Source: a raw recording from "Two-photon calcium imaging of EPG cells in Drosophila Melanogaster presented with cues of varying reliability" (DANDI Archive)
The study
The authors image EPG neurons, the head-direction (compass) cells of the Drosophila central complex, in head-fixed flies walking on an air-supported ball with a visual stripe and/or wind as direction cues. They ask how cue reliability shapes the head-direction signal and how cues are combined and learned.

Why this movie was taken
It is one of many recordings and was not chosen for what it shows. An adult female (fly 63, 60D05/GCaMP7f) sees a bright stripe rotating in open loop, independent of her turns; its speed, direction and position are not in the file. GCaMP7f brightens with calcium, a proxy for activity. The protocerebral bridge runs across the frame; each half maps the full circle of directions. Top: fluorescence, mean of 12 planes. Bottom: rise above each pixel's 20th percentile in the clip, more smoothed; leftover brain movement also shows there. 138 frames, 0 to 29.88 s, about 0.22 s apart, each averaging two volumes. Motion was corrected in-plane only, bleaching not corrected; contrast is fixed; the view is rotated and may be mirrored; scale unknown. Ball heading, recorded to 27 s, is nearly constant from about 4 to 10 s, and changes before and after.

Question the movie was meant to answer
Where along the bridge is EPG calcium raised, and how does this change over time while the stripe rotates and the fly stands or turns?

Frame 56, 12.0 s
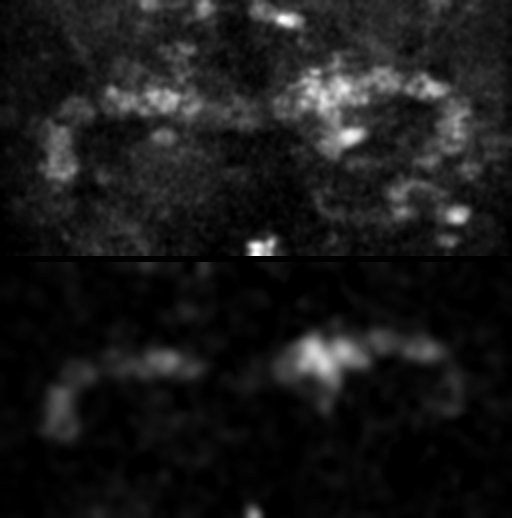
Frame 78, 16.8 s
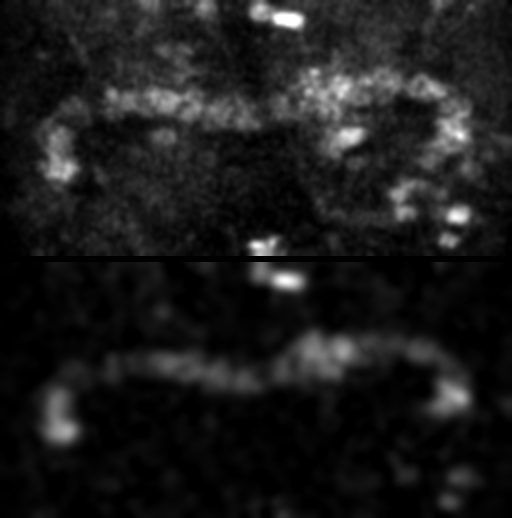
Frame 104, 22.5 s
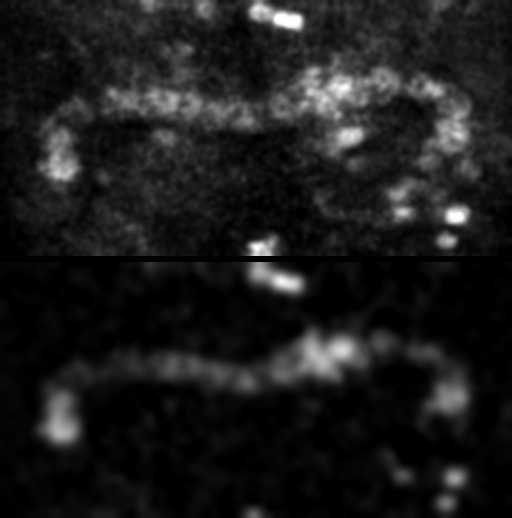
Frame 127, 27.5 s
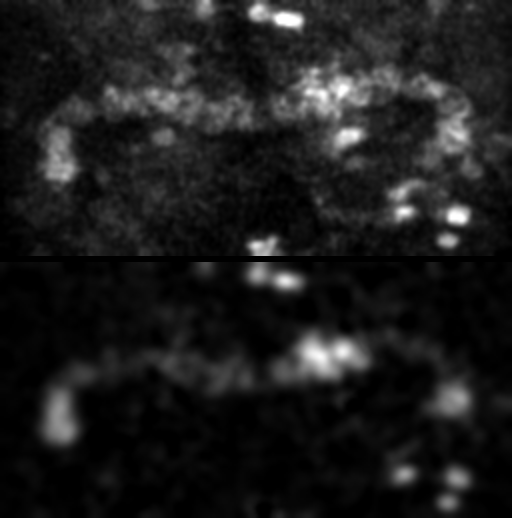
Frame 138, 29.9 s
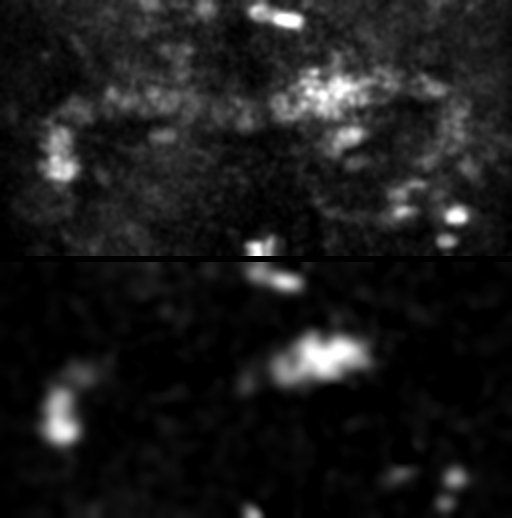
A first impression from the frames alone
During the fast crossing the glomeruli in between are dimmer than both sides, as in a jump rather than a sweep. Seen: at 24.6 s the mid-arch glomerulus is about as bright as its outer neighbours. At 25.5 s the medial right has risen and the outer arch and bend keep a residue, but the mid-arch between them is dimmer than either; 19.6 s looks similar. Inference: a smooth sweep from outer to medial would leave the most recently visited mid-arch glomeruli with the largest sensor residue. A dip there fits an old bump fading while a new one rises. By contrast the backward run at 10.9 s fills this stretch. If real, the compass flows around part of the ring and jumps across another part every lap, perhaps where the stripe crosses an unlit sector.

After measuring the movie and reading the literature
Fly compass may flip across one ring border
In one fly watching a stripe circle it about every two seconds, one block of its compass map faded as the neighbouring block lit up within about a fifth of a second, in 10 of 10 passages through one border, without the bright trailing edge that an evenly moving signal should leave, although the mirror-image site in the other half of the brain did show a modest one.

Two deciding tests could not be run: unaveraged 9 Hz volumes and stripe position are not available. A third, the edge test on the left half and in the same fly's other movie, came out partly against the jump.

EPG neurons should carry one bump of activity round the compass as the stripe circles the fly. The reader saw mid-arch glomeruli dimmer than both neighbours at 25.5 and 19.6 s and inferred a jump.

The dip is there in those frames (118: 0.41, 0.27, 0.92; 91: 0.44, 0.30, 0.59), but they are the extremes: 2 of 10 forward crossings dip by more than 0.1. Mid-arch lies below both sides equally often, 5 of 10, on the opposite crossing, and the same fly's other movie has no deep dip in 21 exchanges. Lower signal at the site adds to the raw contrast.

What holds is the missing excess. In 10 of 10 forward crossings on the right the mid-arch exceeds the outer arch by no more than 0.06, where a uniform sweep should give about 0.5. Lap phase steps 0.43-0.45 cycle at one border per half, not 0.125, and sites across it correlate at -0.7. The opposite crossing does show an intermediate at L1 and the right tip (9 of 10 each).

Against a true jump: the left homologue has an edge excess of +0.18 (9 of 10), and in the same fly's other movie the outgoing edge is brighter by 0.22 (9 of 10). Both fit a crossing of about 0.1-0.15 s. A phase step alone is not proof, since fly 68 swings smoothly yet shows one. An even sweep is therefore excluded in this movie; a jump and a very fast sweep are not separated.

Averaging two volumes per frame mixes both states in one frame and hides anything faster than 0.22 s, so it can make a fast sweep look like an exchange. It cannot create the antiphase of neighbouring glomeruli, nor is averaging 12 planes likely to, since the tear is in both halves. The clip covers 30 s of a block; other times are unknown.

The anticorrelated border recurs in 2 of 5 other movies (same fly and fly 64), weakly elsewhere in fly 68, uncertainly in fly 65, and not in closed-loop fly 43. Its cause is untested.

Flow for small shifts and jump for large ones is already described (PMC9286743). The source applies this rotating stripe in Extended Data Fig. 7, which I could not view. What is left as new is recurrence at one border under continuous rotation.

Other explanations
- Uniform smooth sweep blurred by the sensor: excluded in this movie (10 of 10 crossings at +0.06 or less against about +0.5; step 0.43 against 0.13), under 3%.
- Fast sweep of about 0.1-0.2 s through the border: not excluded; supported by the left half and by the same fly's other movie. About 25-30%.
- Back-and-forth swing that never crosses the border: would also give antiphase blocks. In the main movie L1 rises on one crossing only (+0.35 against +0.06 +/- 0.05) and the incoming block starts at the border edge, which argue against it. In rec_15982057 L1 is raised on both exchanges (+0.26, +0.13), so it is less well excluded there. About 8%.
- Lower expression or range at mid-arch: explains part of the raw dimness, not the anticorrelation; under 5% as a full account.
- Missing or out-of-focus glomerulus at the border: unlikely on the right; the dim patch at left x about 100 is a real weakness there. The slower reverse transition at frame 51 lights both sides of the right border. About 3%.
- Cause (stripe in a poorly seen sector, uneven learned visual map, preferred break on the ring, partial arena gap): cannot be decided. Methods give a 360-degree panorama with one top-row panel missing on the fly's right.

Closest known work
- Nearest opened: PMC9286743, a fly ring-attractor model. It states that the bump shifts smoothly for small displacements and jumps (new bump emerges, old disappears) above about 90 degrees, and cites Seelig & Jayaraman 2015 and Kim et al. 2017 for similar experimental effects (neither opened). Same: exchange instead of sweep. Differs: triggered by abrupt relocation of a strong input. Left as new: only that a fast exchange may recur at one fixed border each lap under continuous stripe rotation, in one fly closely and one more by correlation.
- PMC9729112 (opened): open-loop bar at about 18 degrees/s, bar skips a missing panel directly behind the fly, and cue positions of 150-210 degrees are excluded as unseen. Makes a blind-sector cause plausible; no tear found in the passages read.
- PMC12724720 (opened): bump-cue offsets and plasticity; no passage found on jumps in open-loop rotation.
- PMC12321575 (opened): source, same stimulus; no jump in the text found.
- PMC11349202 (opened): no match.

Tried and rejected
- Dip as a regular signature: rejected (2 of 10 deep dips; 'below both sides' 5 of 10 on both crossings).
- Missing trailing edge as a general property: not supported (left half +0.18; same fly's other movie outgoing edge +0.22).
- Phase step as sufficient evidence of a jump: rejected (fly 68 has it with a smooth swing).
- Mixture of two fixed templates as a full account: rejected, residuals are structured.
- Rounded-bump simulations: one glomerulus was equidistant from both positions; replaced after seeing that they failed, so the plateau model is a post hoc choice.
- Same border in all flies: rejected.
- Not run: deconvolution at 9 Hz (volumes not available), stripe-position test (not in file), per-crossing edge test in flies 64, 65 and 68.

